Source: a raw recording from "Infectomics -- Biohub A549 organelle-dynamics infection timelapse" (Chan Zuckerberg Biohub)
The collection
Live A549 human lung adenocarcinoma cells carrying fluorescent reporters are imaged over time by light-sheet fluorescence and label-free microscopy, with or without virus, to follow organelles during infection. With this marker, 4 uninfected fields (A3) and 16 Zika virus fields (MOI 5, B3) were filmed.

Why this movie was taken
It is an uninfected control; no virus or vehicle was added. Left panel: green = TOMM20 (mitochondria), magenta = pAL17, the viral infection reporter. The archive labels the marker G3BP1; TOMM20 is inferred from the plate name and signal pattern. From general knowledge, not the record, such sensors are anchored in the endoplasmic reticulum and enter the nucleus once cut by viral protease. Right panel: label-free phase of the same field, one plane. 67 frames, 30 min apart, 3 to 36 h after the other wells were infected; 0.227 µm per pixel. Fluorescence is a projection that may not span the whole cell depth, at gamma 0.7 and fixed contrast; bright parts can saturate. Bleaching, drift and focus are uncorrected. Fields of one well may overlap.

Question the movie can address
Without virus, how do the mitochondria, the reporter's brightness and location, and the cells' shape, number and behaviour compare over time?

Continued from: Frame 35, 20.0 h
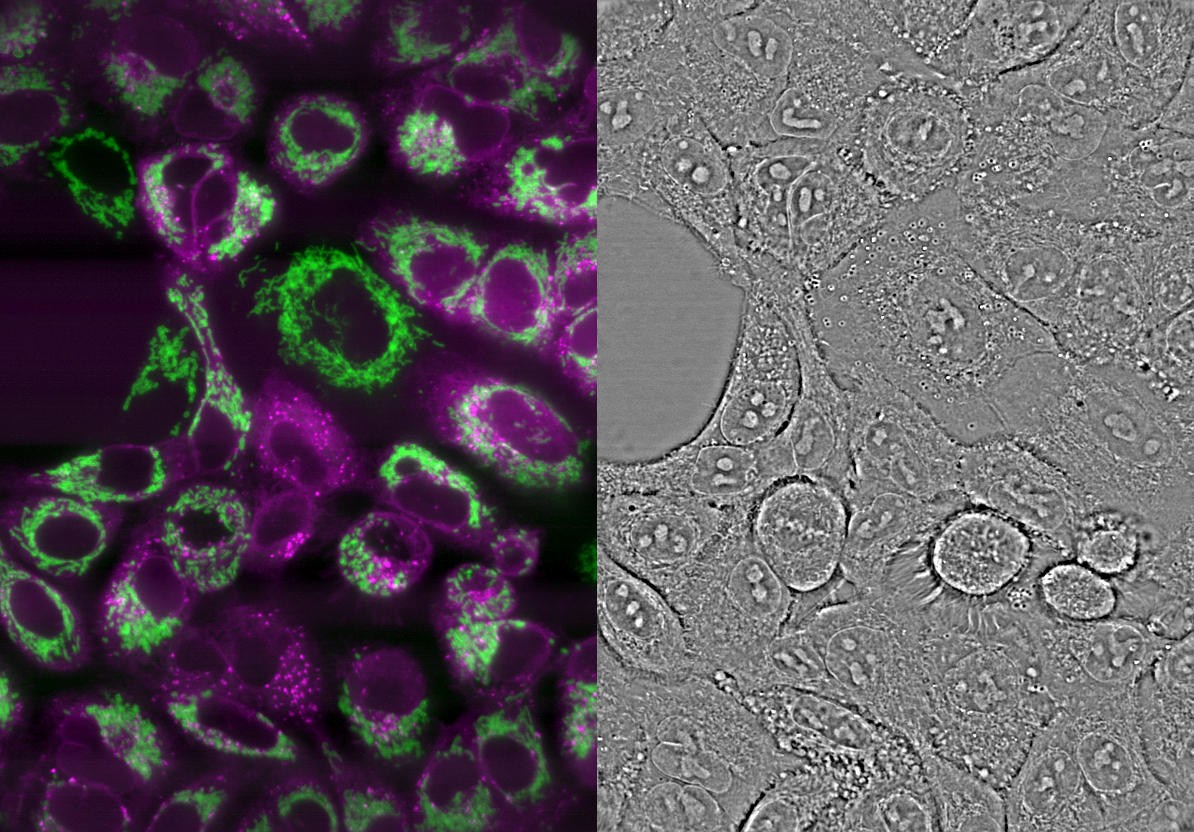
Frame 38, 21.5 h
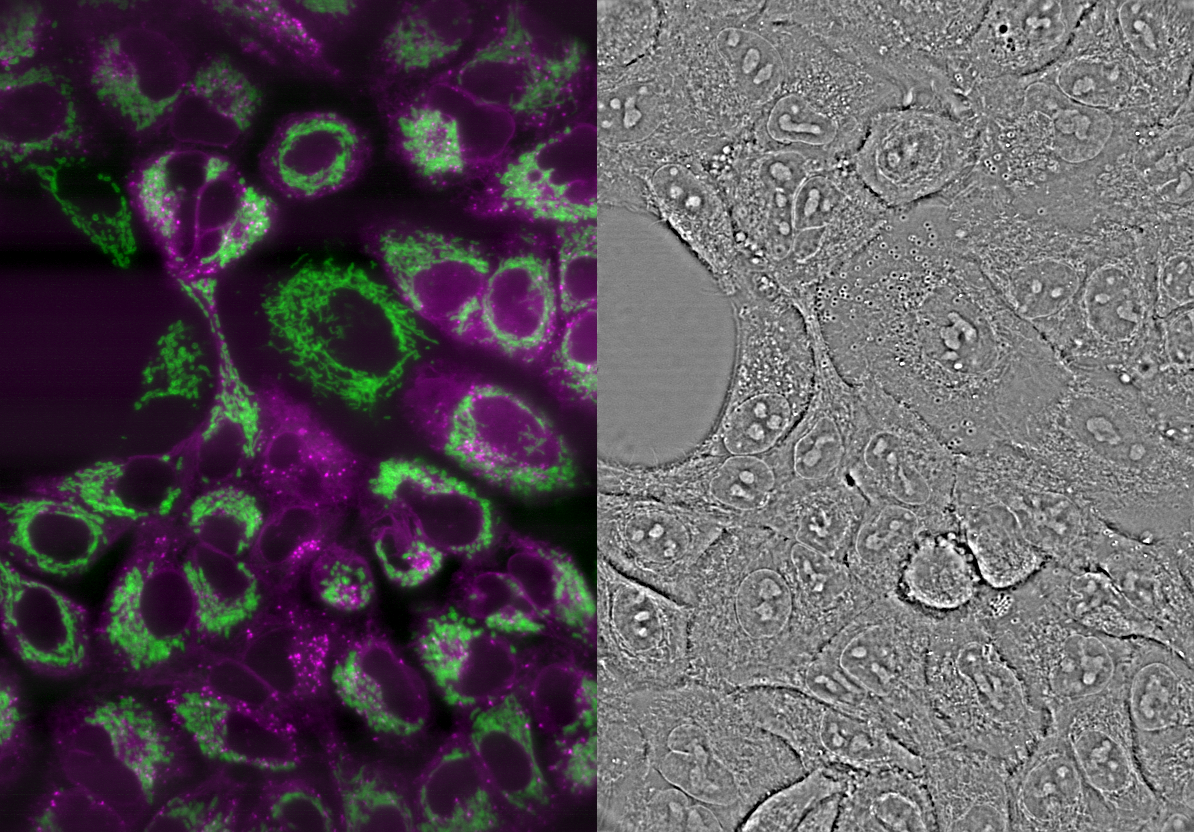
The mitotic burst resolves into divisions, and the two neighbours that rounded together finish at different speeds. The cell with the midline band divides between 20.0 and 20.5 h, confirming a metaphase plate. Its daughters' scattered mitochondria become perinuclear crescents by 21.0-21.5 h, and nucleoli are visible again. The cell on retraction fibres stays round through 21.0 h, its short mitochondria ringing a dark centre, then divides by 21.5 h. One daughter is still round and blebbing; the other is already spreading. The delay may mean slower chromosome alignment, but chromosomes are unlabelled. Both daughters carry sensor puncta.

The earlier two-body division re-spreads by 20.5 h, and the daughter that had looked TOMM20-poor now shows abundant mitochondria, so depth explains that difference better than uneven inheritance.

The ring-shaped-mitochondria cell near the upper group contracts from 21.0 h. It may be entering mitosis, although its nucleus and nucleoli remain intact. The oval cell keeps its nuclear sensor without further gain.

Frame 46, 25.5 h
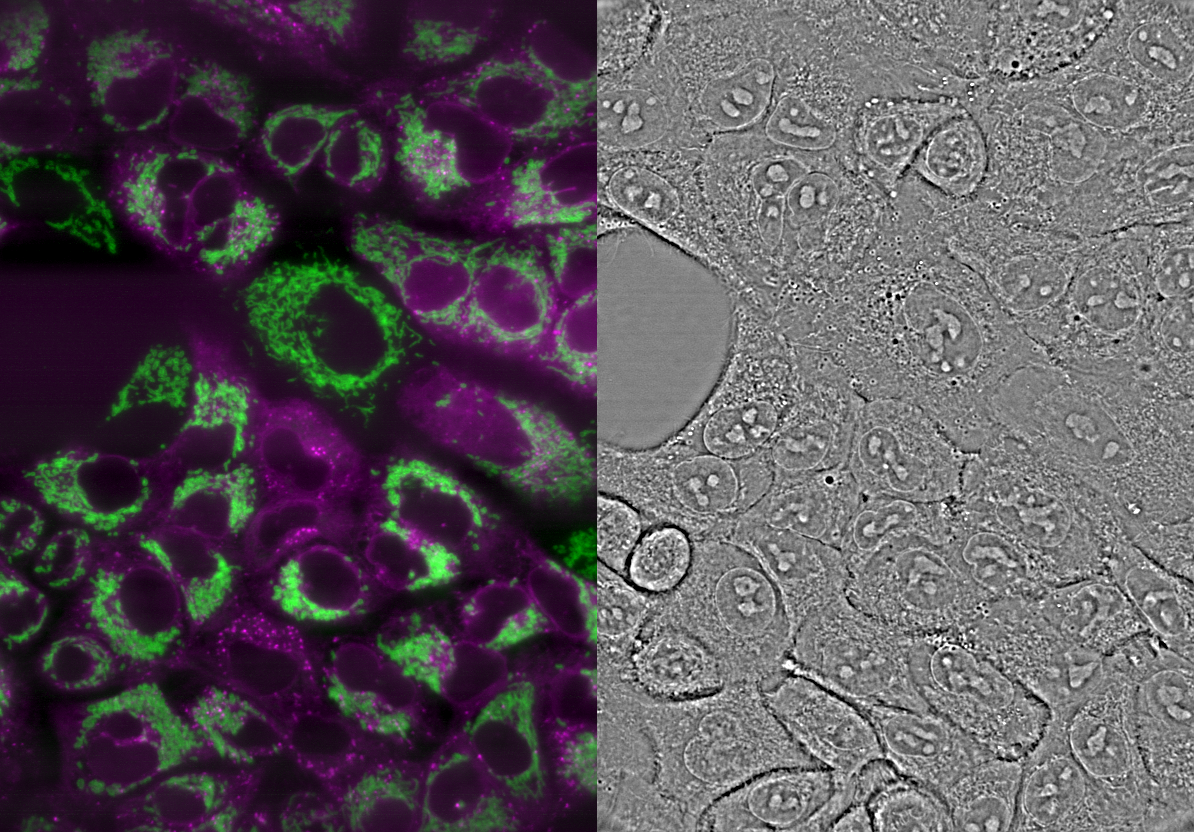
The sheet keeps proliferating without virus. The contracting ring-mitochondria cell was entering mitosis: it is spherical by 22.5 h, stays round with scattered mitochondria through 23.5 h, is two daughters by 24.0 h, and both have nuclei and perinuclear networks again by 25.5 h. Two neighbours at the left border follow. One rounds by 23.5 h, constricts at 24.0 h and has divided by 24.5 h; the other is spherical at 24.5 h, furrows at 25.0 h and is two round daughters with short mitochondria by 25.5 h. The slower pair from 21.5 h re-spread by 22.0 h and rebuilt crescents by 23.0 h.

The stretched cell beside the large gap lets go of its long process between 22.0 and 22.5 h, and its parallel mitochondrial threads return to a compact cap. Release of a distant adhesion probably caused the recoil, supporting network shape following cell shape. Surface beads decorate the paired-nuclei territory above it from about 22 h and recede by 25 h, without rounding or loss of nuclei.

The oval cell's mitochondria shift from around its nucleus to one pole, leaving the sensor diffuse across nucleus and cytoplasm. This resembles repositioning, not infection damage. No other nucleus clearly fills. Cells now also advance on the large gap, whose visible area falls by about a fifth in four hours, to roughly 1,000 µm².

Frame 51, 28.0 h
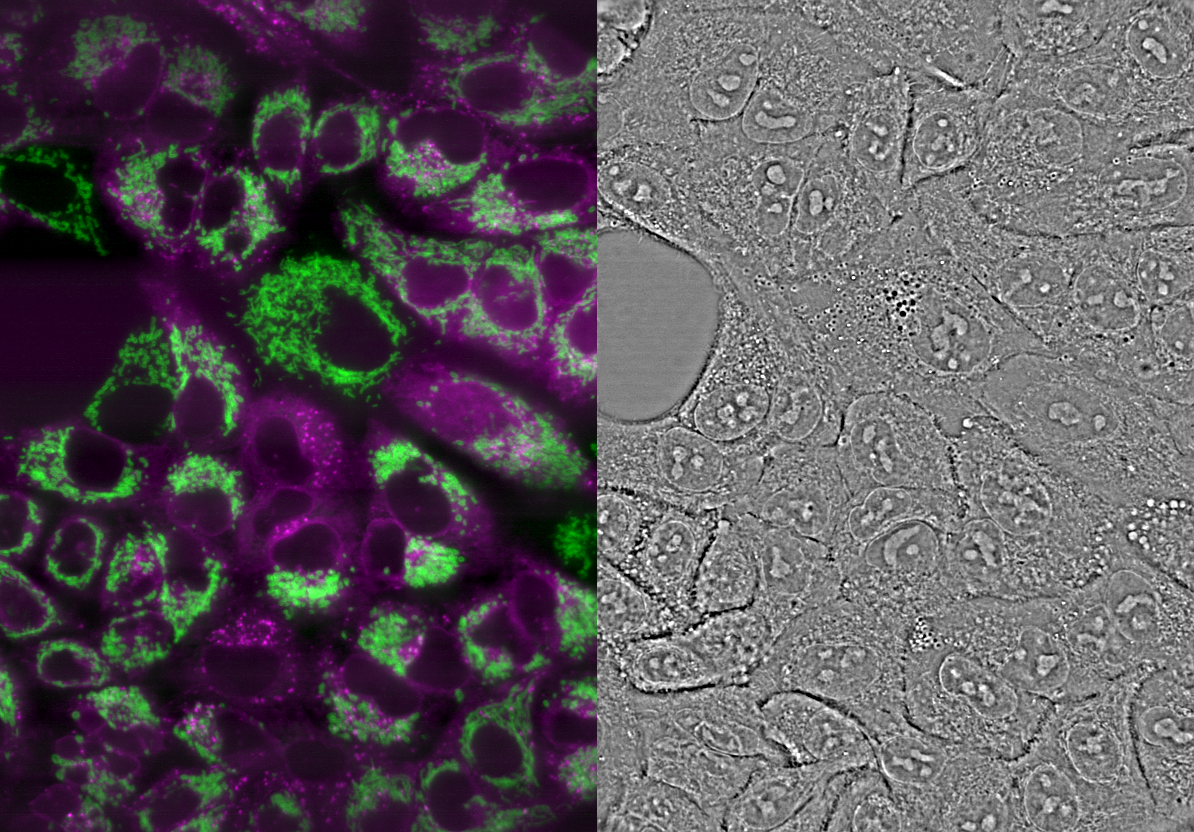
Uninfected cells keep dividing as the sheet fills. In the lower-left group, a flat cell rounds by 26.0 h, its compact mitochondrial crescent breaking into scattered pieces mixed with sensor puncta. It blebs while still round at 26.5 h and has re-spread by 27.0 h, probably as two daughters. A neighbour is partly rounded at 27.0 h, spherical at 27.5 h with short mitochondria ringing a dark centre, and has become two flattening cells by 28.0 h. Other cells round at the field edges. The left-border daughters have also re-spread and rebuilt perinuclear rings.

Surface beads return at 26.5 h around the cell territory with closely paired nuclei above the strongly TOMM20-positive cell, then largely recede by 28.0 h without rounding or nuclear loss. Such recurrent beading therefore need not follow mitosis; local edge retraction is a possible cause.

One non-dividing cell's sensor cluster disperses while another's gathers beside its nucleus, so traffic probably runs both ways. The oval cell's mitochondria spread back from one pole. No new nucleus clearly gains sensor, and the large gap keeps narrowing.

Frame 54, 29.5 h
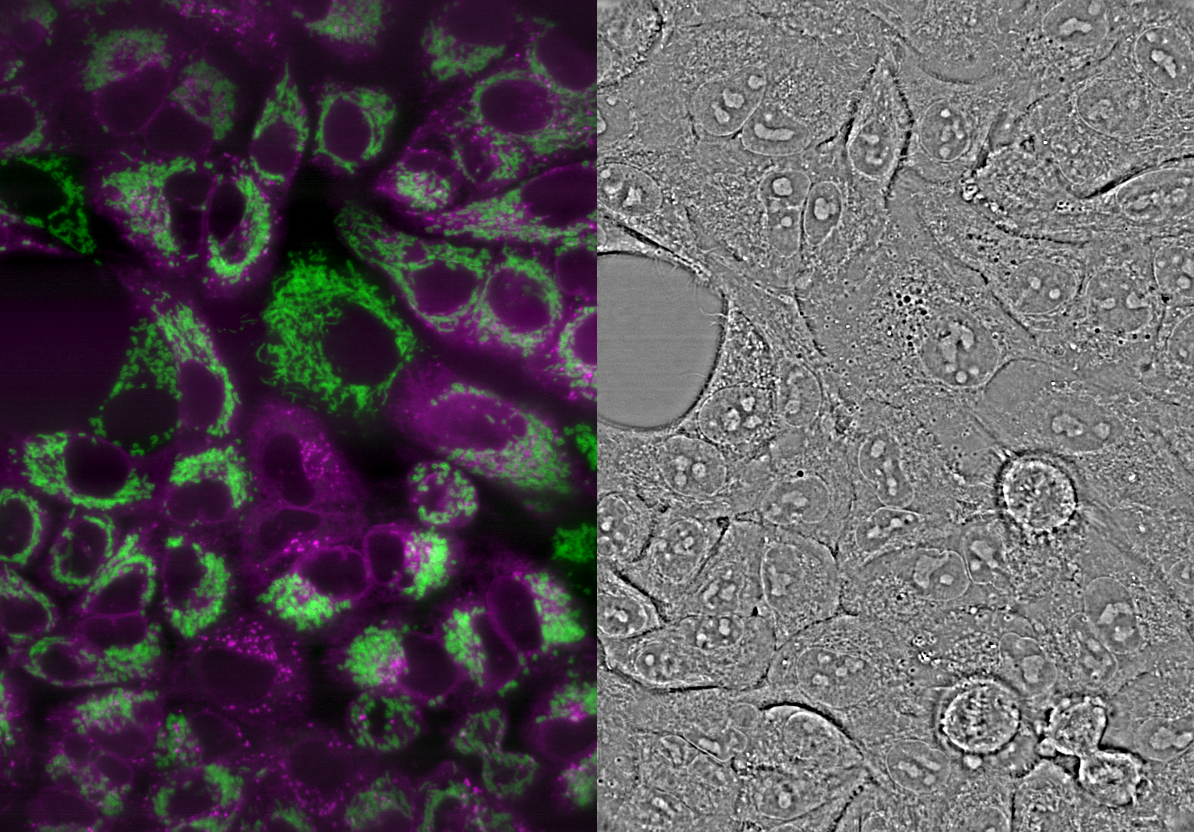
Four cells pass through mitosis together, so uninfected cells still proliferate in a nearly closed sheet. The upper-right cell moves fastest: it is flat at 28.0 h, round with scattered mitochondria at 28.5 h, blebbing violently at 29.0 h and largely flattened by 29.5 h, probably as two daughters with separate mitochondrial clusters. A lower-right cell shows a midline band, probably a metaphase plate, at 29.0 h, then becomes two blebbing bodies joined by a narrow bridge. Its neighbour contracts at 29.0 h and is round with a similar band by 29.5 h.

Below the oval cell, another cell retracts at 29.0 h while sensor crosses its previously dark nucleus, probably as the envelope folds or breaks down. By 29.5 h it is spherical, its crescent split into short mitochondria around a sensor-speckled centre. Sensor in that nuclear region therefore need not mean protease cleavage. The oval cell's mitochondria gather beside its still sensor-filled nucleus, and no interphase nucleus clearly joins it.

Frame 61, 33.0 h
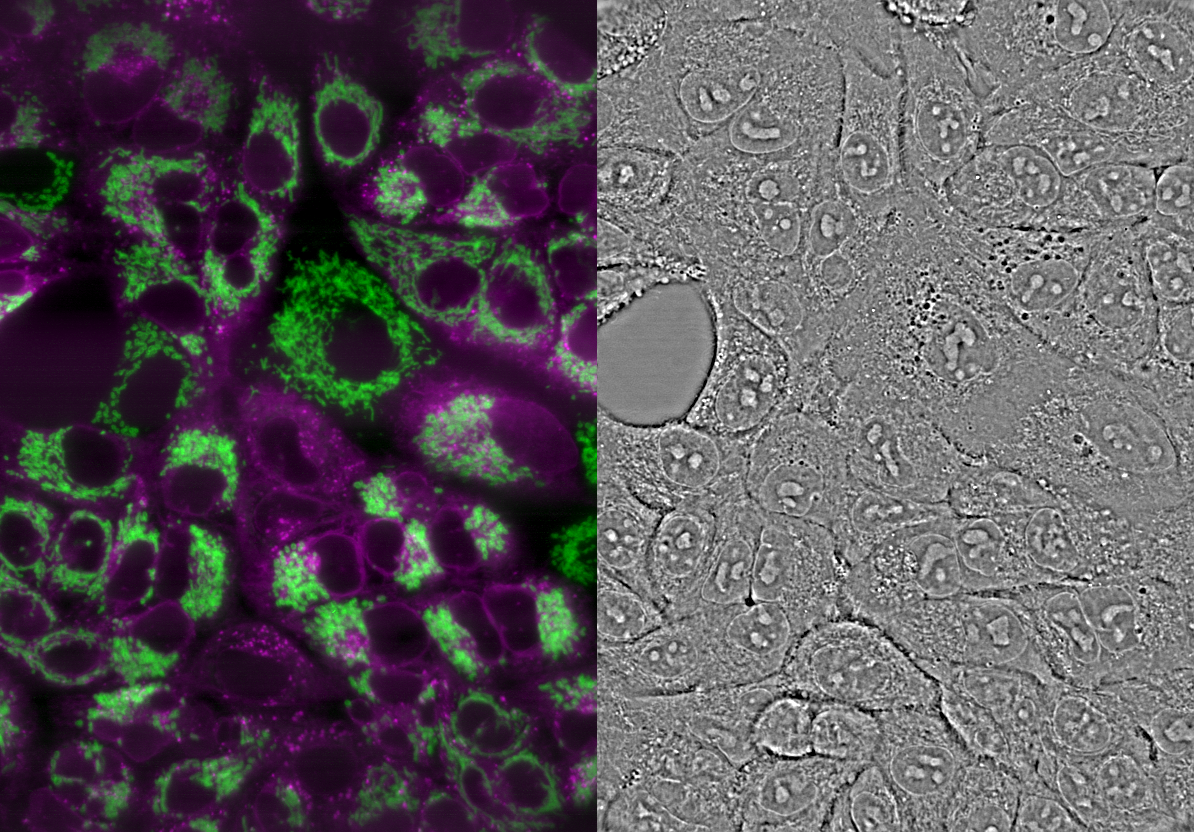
The four mitoses resolve into daughters, and the sheet's proliferation continues. The cell below the oval cell divides by 30.0 h. Its scattered mitochondria regather by 31.0 h and form compact caps beside both nuclei by 32.0 h. Those nuclei are now dark inside sensor rims, so the sensor that crossed the mother's nucleus at 29.0 h was transient mixing during mitotic entry. Its sensor probably stayed ER-anchored and was excluded as the envelopes resealed.

The second lower-right cell is still round at 30.0 h and has probably divided by the time both lower-right groups lie largely flat at 32.0 h. In the upper right, two dark nuclei with separate mitochondrial caps support the division inferred earlier, and the neighbour with a long nucleus rounds at 30.5 h, blebs at 31.0 h and leaves two nuclei by 31.5 h. Another lower cell rounds by 31.0 h, is two round daughters by 31.5 h and is still refractile at 33.0 h.

The filled nuclei now fade without division. In the bright-nucleus daughters, nuclear sensor drops from about three quarters of the neighbouring cytoplasm at 26.5 h to less than half at 33 h. The oval cell's falls from near cytoplasmic level at 28 h to about half, as its mitochondria shift to the opposite pole. Loss relative to cytoplasm argues against bleaching alone; export, degradation or less overlying ER could cause it. The large gap loses about a third of its area as cell edges advance.

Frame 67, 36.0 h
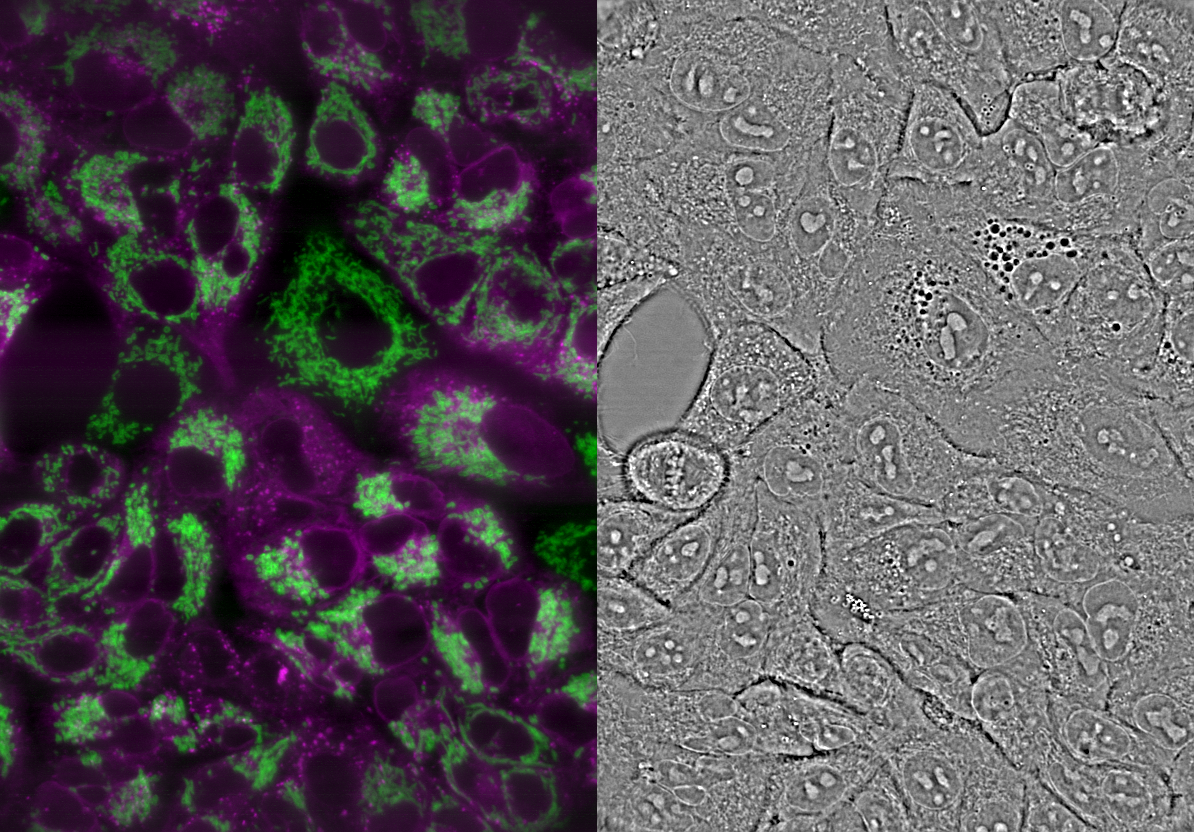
The sheet is still cycling at the end of the movie, 36 h without virus. In the lower group, the sensor-punctate, TOMM20-poor cell rounds by 34.5 h with its puncta dispersed, then becomes blebbing, separating bodies by 35.0-35.5 h. They flatten by 36.0 h, probably as daughters carrying separate puncta clusters. Below the large gap, a cell keeps its perinuclear network through 35.0 h. By 36.0 h it is spherical, with short mitochondria around a midline band, probably a metaphase plate. An upper-right cell rounds by 35.5 h and blebs by 36.0 h, so it may be exiting mitosis, but daughters are not resolved.

Dark droplets beside the strongly TOMM20-positive cell's nucleus and toward its upper neighbour look larger and more clustered. They may be growing or fusing lipid droplets, though focus could contribute. The cell keeps its mitochondrial network, arguing against acute damage.

The oval cell's nuclear sensor has faded to about half the level of its cytoplasm, and the bright-nucleus daughters stay similarly dim. No other interphase nucleus clearly fills, so the virus-free baseline is a few nuclei whose filling lasts many hours and then declines amid normal turnover.

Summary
Uninfected A549 cells spread, divide and pack into a nearly closed sheet. Cells cover the central and lower gaps by about 15.5 h. The large gap narrows slowly to 17 h, then steadily: its visible area falls from about 1,950 µm² (3 h) to 1,500 (17 h), 1,000 (25.5 h) and 450 (36 h). A slight drift of the field may add to this. Divisions recur from 7 to 36 h, with clusters near 20 and 29.5 h. At entry, cells retract and round up, and mitochondrial networks become short pieces around a dark centre, probably through mitotic fission. Daughters then re-spread, often blebbing, and rebuild perinuclear networks within about one to three hours. Between divisions, mitochondria shift among caps, rings and crescents, and they follow cell stretching and recoil (14.5-22.5 h).

The sensor mostly rims dark nuclei, as expected for ER anchoring, with puncta in some cells. One cell with a sensor-filled nucleus divides at 9.0-9.5 h, and both daughters' nuclei refill by 10 h. A second such cell, at the field edge, divides at 19.0-19.5 h and its daughters refill too. An oval cell shows nuclear sensor from 17-20 h. The first lineage and the oval cell fade after about 28 h. No death is resolved.

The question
The movie answers it clearly for this field's mitochondria and behaviour, and partly for the sensor. Mitochondria remain networked outside mitosis, without lasting fragmentation or collapse (3, 20, 36 h). Cells become more numerous and tightly packed, with transient rounding and blebbing (9, 20, 36 h). Sensor stays outside most nuclei. In the exceptions it mostly stays below the neighbouring cytoplasm, at about three quarters of it in the first lineage, and is not clearly concentrated in the nucleus. In a rough check of one infected field from the same plate, the strongest nuclei exceed twice their surrounding signal from 26 h, so the filled nuclei here fall short of that pattern. The sensor's brightest parts dim steadily (3 versus 36 h), and two other fields of this well dim alike. Dilution by division, puncta dispersal, bleaching or focus could each contribute, so brightness trends are unreliable. This movie alone measures no viral effect and does not test cleavage.

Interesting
First, nuclear sensor arises without virus, reappears in daughters' nuclei after mitosis, then fades relative to cytoplasm in the first lineage. The mitotic centre turns dark (9.0 h), as expected if most sensor is on membranes, so ER over the nucleus competes with a mobile fragment as the cause. The refilling and fading are clear; the cause is not. Fragment blotting, FRAP, optical sections and a nuclear reference marker would test this.

Second, the lower sensor-rich cell passes most of its puncta to one daughter (8.0-9.0 h), and the imbalance lasts to 17 h. Uneven lysosome or aggregate inheritance could make sensor brightness differ between sisters. I am fairly confident of the bias in this pair, not of its generality. Lysosome labelling and tracking of many divisions would test it.

Third, the large, strongly TOMM20-positive cell never visibly divides, while dark droplets near it and its upper neighbour multiply and enlarge, roughly doubling in number from 28 to 36 h. It may be senescent or polyploid, with lipid accumulating nearby. Non-division is clear; the interpretation is speculative. DNA content, senescence markers and a neutral-lipid dye would test it.

